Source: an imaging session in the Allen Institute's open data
# Amid flashing pictures, long pauses rouse a few inhibitory cells at the top of visual cortex

When this mouse stopped running, most inhibitory neurons in its primary visual cortex quietened within three seconds. About then, a small group near the cortical surface began to do the opposite. Over the next six or seven seconds their calcium signal climbed from a third above baseline to nearly 80% above. They did so while pictures were flashing on the screen, and not in later pauses facing a blank screen or a film. Their activity came in shared bursts, most often a quarter of a second after a picture had disappeared.

The mouse hardly performed its task. It spent much of the hour alternating between sprints and pauses in front of an unchanging rhythm of images. The session therefore shows how movement, stillness and vision recruit different inhibitory cells at different depths, with almost no reward in play.

## The circuit and the experiment

Cortical inhibition comes from several families of neurons. Parvalbumin (PV) cells mostly inhibit the cell bodies of excitatory neurons, and somatostatin (SST) cells their dendrites. VIP cells mostly inhibit other inhibitory cells, SST cells above all, and are inhibited by them in return. Layer 1, the thin sheet at the surface, holds further types, including neurogliaform cells. These sit among the dendritic tips of excitatory neurons, where input from the thalamus and other cortical areas arrives.

In this five-month-old male mouse, inhibitory neurons of every family made the calcium indicator jGCaMP8s. The recording does not tell the families apart, so every cell identity suggested below is a guess. A two-photon microscope followed 421 cells about 11 times a second, in eight stacked planes 400 µm wide. The planes lay 38 to 303 µm deep, roughly from layer 1 to the bottom of layer 2/3. Activity is given as fluorescence above baseline (% ΔF/F), and differences as points on that scale. The signal is a slow, indirect measure of firing.

The head-fixed mouse stood on a running disc. It saw five minutes of grey screen, an hour of flashing images, five more minutes of grey, and five minutes of a repeated film. During the hour, one of eight natural images appeared for 0.25 s every 0.75 s. The image repeated until it changed to another, and a lick just after a change earned water. On 191 occasions a flash was left out. In the standard protocol these eight images are a second set, introduced after training and already seen on an earlier day.

The mouse earned water on only 20 of 324 scored changes. It moved for 78% of the first twenty minutes and 39% of the last twenty.

Four descriptive names, cut from largely continuous variation, cover about two-thirds of the cells, and 27 cells fit more than one. *Pause cells* climb during long stillness. *Running cells* follow speed closely. *Gap cells* rise when a flash is left out. *Image cells* are driven by the flashes and fall when one is left out.

## Twenty-three cells climb during long pauses

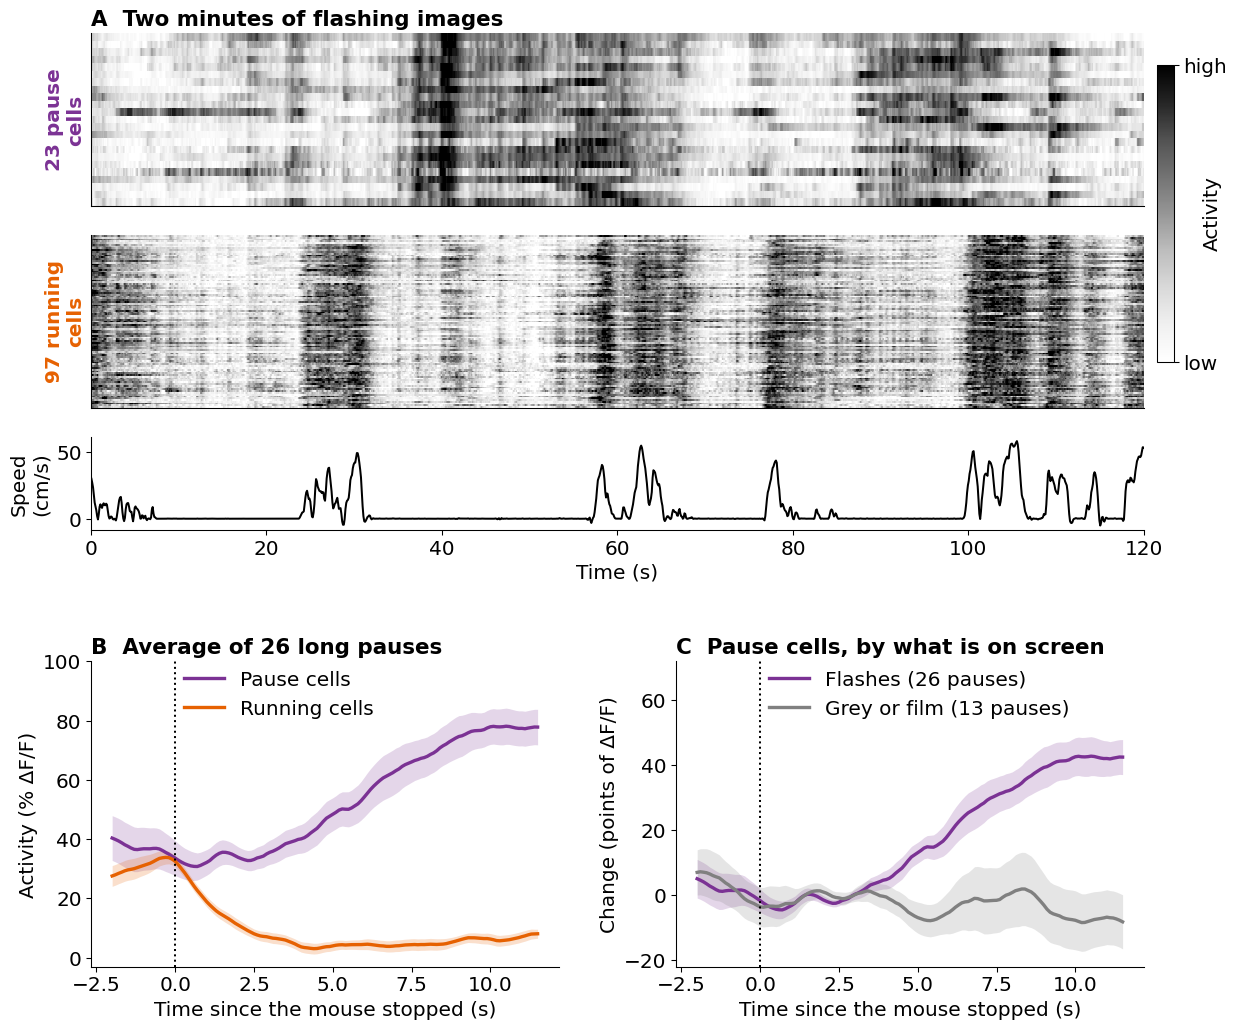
During the flashes the mouse made 26 pauses longer than 12 s. In these, 23 cells (5%) rose reliably by more than 20 points between the first few seconds and the time beyond nine seconds. Another 54 cells rose by smaller amounts. The 23 pause cells stayed near 33% ΔF/F for about three seconds, then climbed to about 78% by ten seconds (panel B). They rose in 24 of the 26 pauses. In single pauses the rise could be abrupt and its delay varied (panel A), so the smooth average partly reflects switches made at different times.

Twenty of the 23 lay at 112 µm or shallower, in or just below layer 1. They made up 13% of the cells there and 1% of those deeper. They were scattered across the field yet fluctuated together. With the average effects of image and running removed, their pairwise correlation was 0.56, against 0.19 for all pairs. It was still 0.55 for pause cells more than 300 µm apart.

The climb is not a product of picking cells. Cells chosen from half of the pauses rose by 32 to 39 points in the other half, and randomly shifted pause times almost never yielded such cells. Nor is the surrounding tissue or a shift in focus a likely source. The pause cells' raw fluorescence rose by 20% and that of the tissue around them by 2.5%, while 58 neighbours within 50 µm did not rise on average.

Stillness alone was not enough. The climb averaged 40 points during flashes and −5 points in 13 equally long pauses during the closing grey screen and the film (panel C). Those pauses all came at the end of the session, so a change in the animal's state could contribute. During the film the preference even reversed: the pause cells averaged 46% ΔF/F during running and 20% at rest.

Other work offers candidates. Bugeon and colleagues (2022) identified imaged interneurons by their gene expression. They found that one neurogliaform subtype and a putative layer 1 VIP type were more active in quiet, synchronised cortex than during running, unlike their close relatives. Across types, a preference for rest went with inhibitory receptors for acetylcholine. The pause cells may belong to one of these types, and their delay may reflect the decline of acetylcholine or another arousal signal. The fit is imperfect, since those types preferred rest on a grey screen and the pause cells did not.

## At rest, the pause cells burst after the image has gone

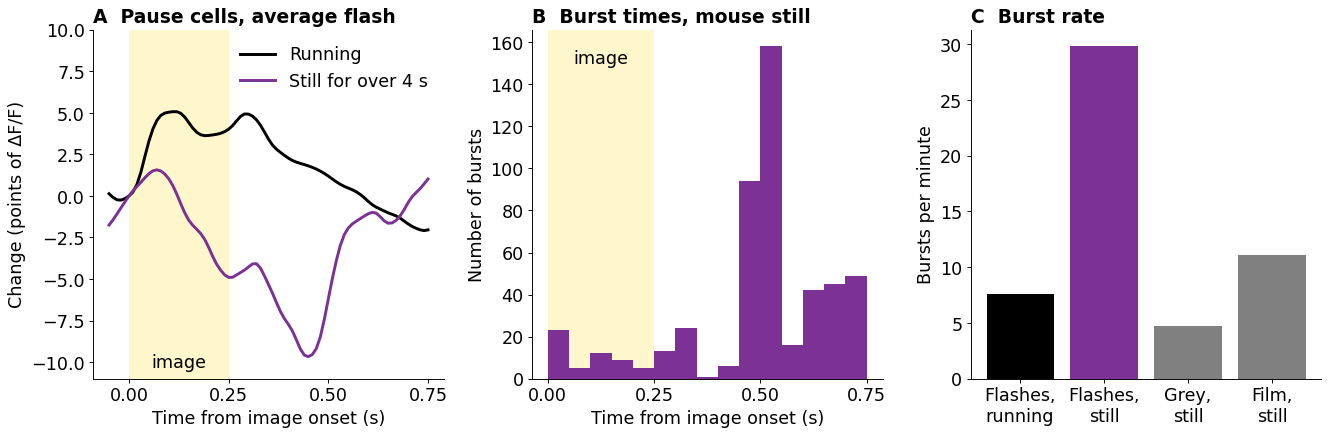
Stillness changed when the pause cells were active as well as how much. During running, a flash raised their signal by about 5 points within 0.1 s, an ordinary visual response. After more than four seconds of stillness, the same images gave almost no early rise. The signal sank by 10 points until 0.45 s after image onset, then jumped back by about 8 points while the screen was grey (panel A).

That jump is the average of larger, intermittent bursts, counted here as rises of at least 20 points in the group's mean within 0.2 s. Of about 500 bursts while the mouse was still, roughly half fell between 0.45 and 0.55 s after image onset, a window covering 13% of the cycle (panel B). These followed about 30% of showings of three of the pictures, but only 5% of another. The disc showed no matching movement. Bursts came 30 times a minute during stillness with flashes and 8 times a minute during running. During stillness they came 5 times a minute on grey and 11 times during the film (panel C).

The pause cells showed a strong form of a wider event. At rest, the mesh of inhibitory processes between the cell bodies brightened in three steps, at about 0.03, 0.27 and 0.47 s. The first two match the image appearing and disappearing. The third matches nothing on the screen, and it was absent during running. Most other cells also had a larger late rebound at rest, typically about a third the size of the pause cells' gain.

The last two steps are 0.2 s apart. Visual stimuli are known to set off oscillations of 3 to 5 cycles per second in awake mouse visual cortex (Einstein and colleagues, 2017). Such rhythms have been tied to the loop between cortex and thalamus (Nestvogel and McCormick, 2022), although their origin is debated. A plausible reading is that the end of each image pushes the resting circuit into a brief silence and then a rebound, which recruits the pause cells. If their dendritic neighbours are their targets, input to layer 1 would be inhibited most between pictures.

No voltage was recorded, so the oscillation is inferred. Nor did bursts need the immediately preceding flash. There were 22 in 51 omitted cycles at rest, about the usual rate, though only five fell in the usual window. The flashes seem to time the bursts and to sustain a burst-prone state, without being the trigger for each one.

## Running recruits a band of large cells about 200 µm down

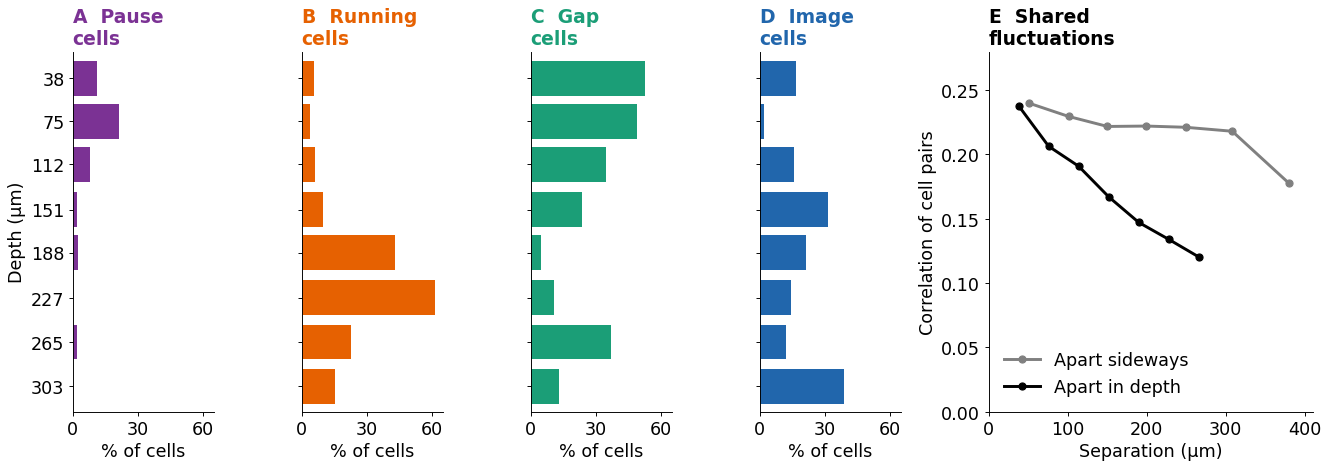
Running raised activity in 345 of the 421 cells (82%) and lowered it in 45 (11%). Broad excitation of interneurons by running during visual stimulation is well known (Pakan and colleagues, 2016). The surprise is how narrowly the closest followers were placed. The 97 running cells, whose correlation with speed exceeded 0.5 over the last 45 minutes of flashes, made up 55% of the cells at 188 and 227 µm and only 11% elsewhere (panel B).

These cells were large, with a median cross-section of 185 µm² against 142 µm² for the rest. They reached half of their rise about 0.2 s after the disc began to turn. Their activity went from 13% ΔF/F at rest to 34% at a slow walk of 2 to 10 cm/s, and reached 56% above 50 cm/s. About half of their range thus signalled simply that the animal was moving. A repeated flash added just 3 points, a quarter of its effect on the image cells.

The band was present in both early and late running. It survived subtracting the whole signal of the surrounding tissue, which left 42% against 8%. A shift in focus would be expected to dim many cells as it brightened others, yet 71 of the 75 cells at 227 µm rose. The running cells also rose with movement on the grey screen, though by 27 points compared with 41 during flashes.

Their size and weak response to any one flash would fit PV basket cells pooling the activity of an aroused local network. That guess has a difficulty: Bugeon and colleagues found putative PV basket cells in the upper layers to be suppressed by running. Whatever their type, their quietening tilts inhibitory activity towards the surface. During a run, cells at every depth down to 265 µm averaged about 40% ΔF/F. In long pauses the band fell to about 12%, while the top two planes fell only to about 29%.

## Shared fluctuations spread sideways and persist without images

Cells fluctuated together across the whole field, with little sign of small columns. After removal of the average effects of image and running, cells in neighbouring planes had a correlation of 0.24 when about 50 µm apart sideways. It was still 0.22 at 300 µm and fell to 0.18 only for the most distant pairs. Separation in depth mattered more, taking the correlation from 0.24 at 38 µm to 0.12 at 265 µm (panel E above). About half of that fall arose because the deepest cells were weakly correlated even with each other, at 0.12.

Much of this structure needed no stimulus. Pairs that fluctuated together during the flashes also did so on the closing grey screen, and the two patterns correlated at 0.64. The match to the opening grey screen, when the mouse ran almost constantly, was 0.52. Similar image preference was a much poorer guide to which cells were active together on grey, at 0.21. The pause cells remained a group on the closing grey screen, with a correlation of 0.51 against 0.19 for all pairs, even though they no longer climbed during pauses.

The probable cause is that cell types are sorted by depth and that each type shares widespread inputs, including arousal signals that running speed does not capture. Electrical coupling, which is common between interneurons of one type, could add to this. Correlations alone cannot separate the two.

## A missing image lets cells move towards their grey-screen level

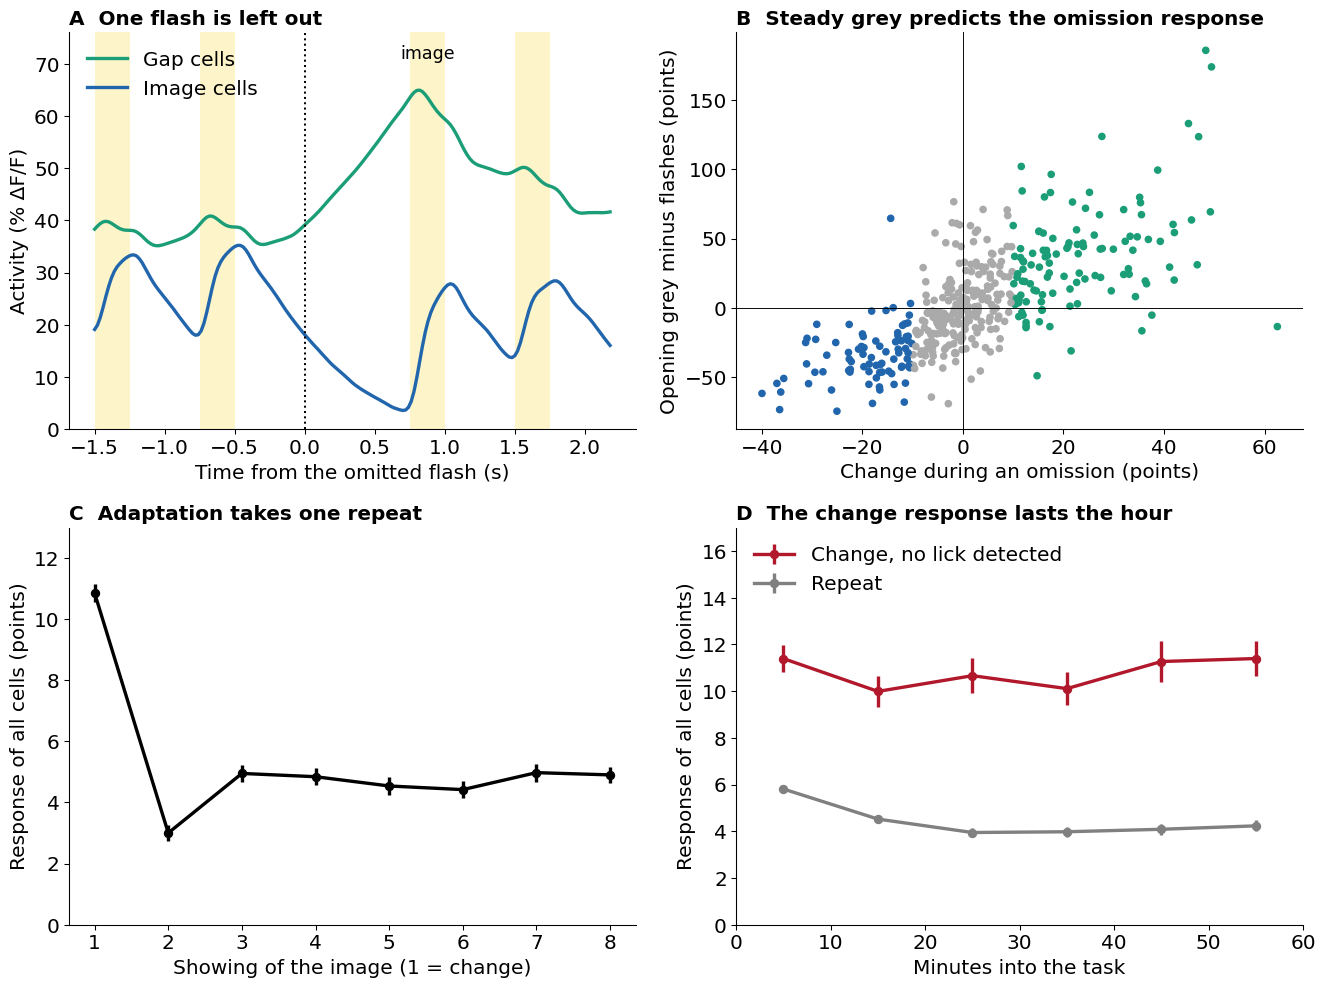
When a flash was left out, 115 gap cells (27%) rose by more than 10 points, on average by 22. The 78 image cells (19%) fell by more than 10 points, on average by 18 (panel A). Alternate omissions gave nearly the same pattern (correlation 0.98). Gap cells rose whether the mouse ran or stood still, but stillness widened the response. An omission lifted about half of all cells by more than 10 points at rest, against a quarter during running. The pause cells rose by 23 points at rest and fell by 6 during running.

Gap cells made up half of the cells at 38 and 75 µm and only 9% in the running band. They reappeared at 265 µm, where they were 37%, though that peak rests on a single plane.

Such a rise looks like a signal that an expected image is missing, but most of the evidence here favours something simpler. It began 0.3 s before the flash was due, as it did between ordinary flashes, and continued until the next image cut it off. A cell's omission response was also predicted by how its activity on the opening grey screen differed from its activity during flashes (rank correlation 0.74, panel B). Against a fixed baseline, gap cells were 36 points more active on that screen and image cells 35 points less, before any image had been shown in the session.

The same ordering held at the end. With the mouse still, gap cells averaged 74% ΔF/F on grey, 34% during late flashes and 13% during the film. Image cells ran the other way, at 4%, 24% and 38%. The more continuously the screen held a picture, the more the gap cells were held down.

This fits known biology. VIP cells are suppressed by familiar images and ramp up during omissions, whereas novel images drive them (Garrett and colleagues, 2020). VIP and SST cells prefer weak and strong contrast respectively (Millman and colleagues, 2020). Electrical recordings show cortical firing ramping straight through the time of an omitted image (Nitzan and Buzsáki, 2025). The gap cells probably include VIP cells and layer 1 types, released from inhibition by SST-like image cells. If so, this second image set was already being treated as familiar.

The ramp did grow, from 18 points in the first twenty minutes to 26 in the last, a trend that reduced running did not fully explain. Growing familiarity and a drift in arousal are both possible causes.

## Image changes reach nearly every cell, with or without a lick

A changed image evoked 2.4 times the response of the same image after several repeats, 10.9 against 4.5 points. The excess was reliable in 365 cells (87%) and appeared in all four groups, including the gap cells. Adaptation was complete after one repeat (panel C). The dip at the second showing is probably exaggerated by calcium still decaying from the first.

The excess did not depend on a detected lick. It was 6.5 points on the 21 changes followed promptly by one and 6.4 on the rest, and it was intact when the mouse was motionless. Population activity distinguished a single change from the preceding flash with 86 to 91% accuracy in held-out parts of the hour, where chance is 50%.

The change response did not fade over the hour (panel D). The response to repeats fell from about 6 to 4 points, which looks like slow habituation but mostly reflects the mouse running less. During running alone it was 5.9 points in the first ten minutes and 6.4 in the last ten.

The animal did react to changes. On 121 changes that came during running with no detected lick, it slowed from 35 to 24 cm/s within about half a second, compared with 35 to 32 cm/s on repeats and 33 to 25 on omissions. Braking to changes was clear for the first forty minutes and no longer reliable in the last twenty, when the cortical response was as large as ever. The lick sensor may also have missed licks, since only 7 of 25 water deliveries were followed by a detected one. Either way, the low score does not reflect a failure of this cortex to register changes.

The probable mechanism is adaptation specific to each image in the excitatory cells and synapses that feed the interneurons. A new image engages inputs that have been resting, and interneurons that pool many such inputs nearly all feel the difference.

## What one session can say

These measurements come from one patch of cortex in one mouse, with no measure of pupil size or eye position and no record of the excitatory cells being inhibited. Within those limits, the upper 300 µm held at least three interacting influences on inhibitory cells: whether a picture was present, whether the animal was moving, and how long it had been still. The third was strongest in about one cell in twenty. Identifying those cells by their gene expression, and recording cortical voltage during their bursts, would test these ideas.

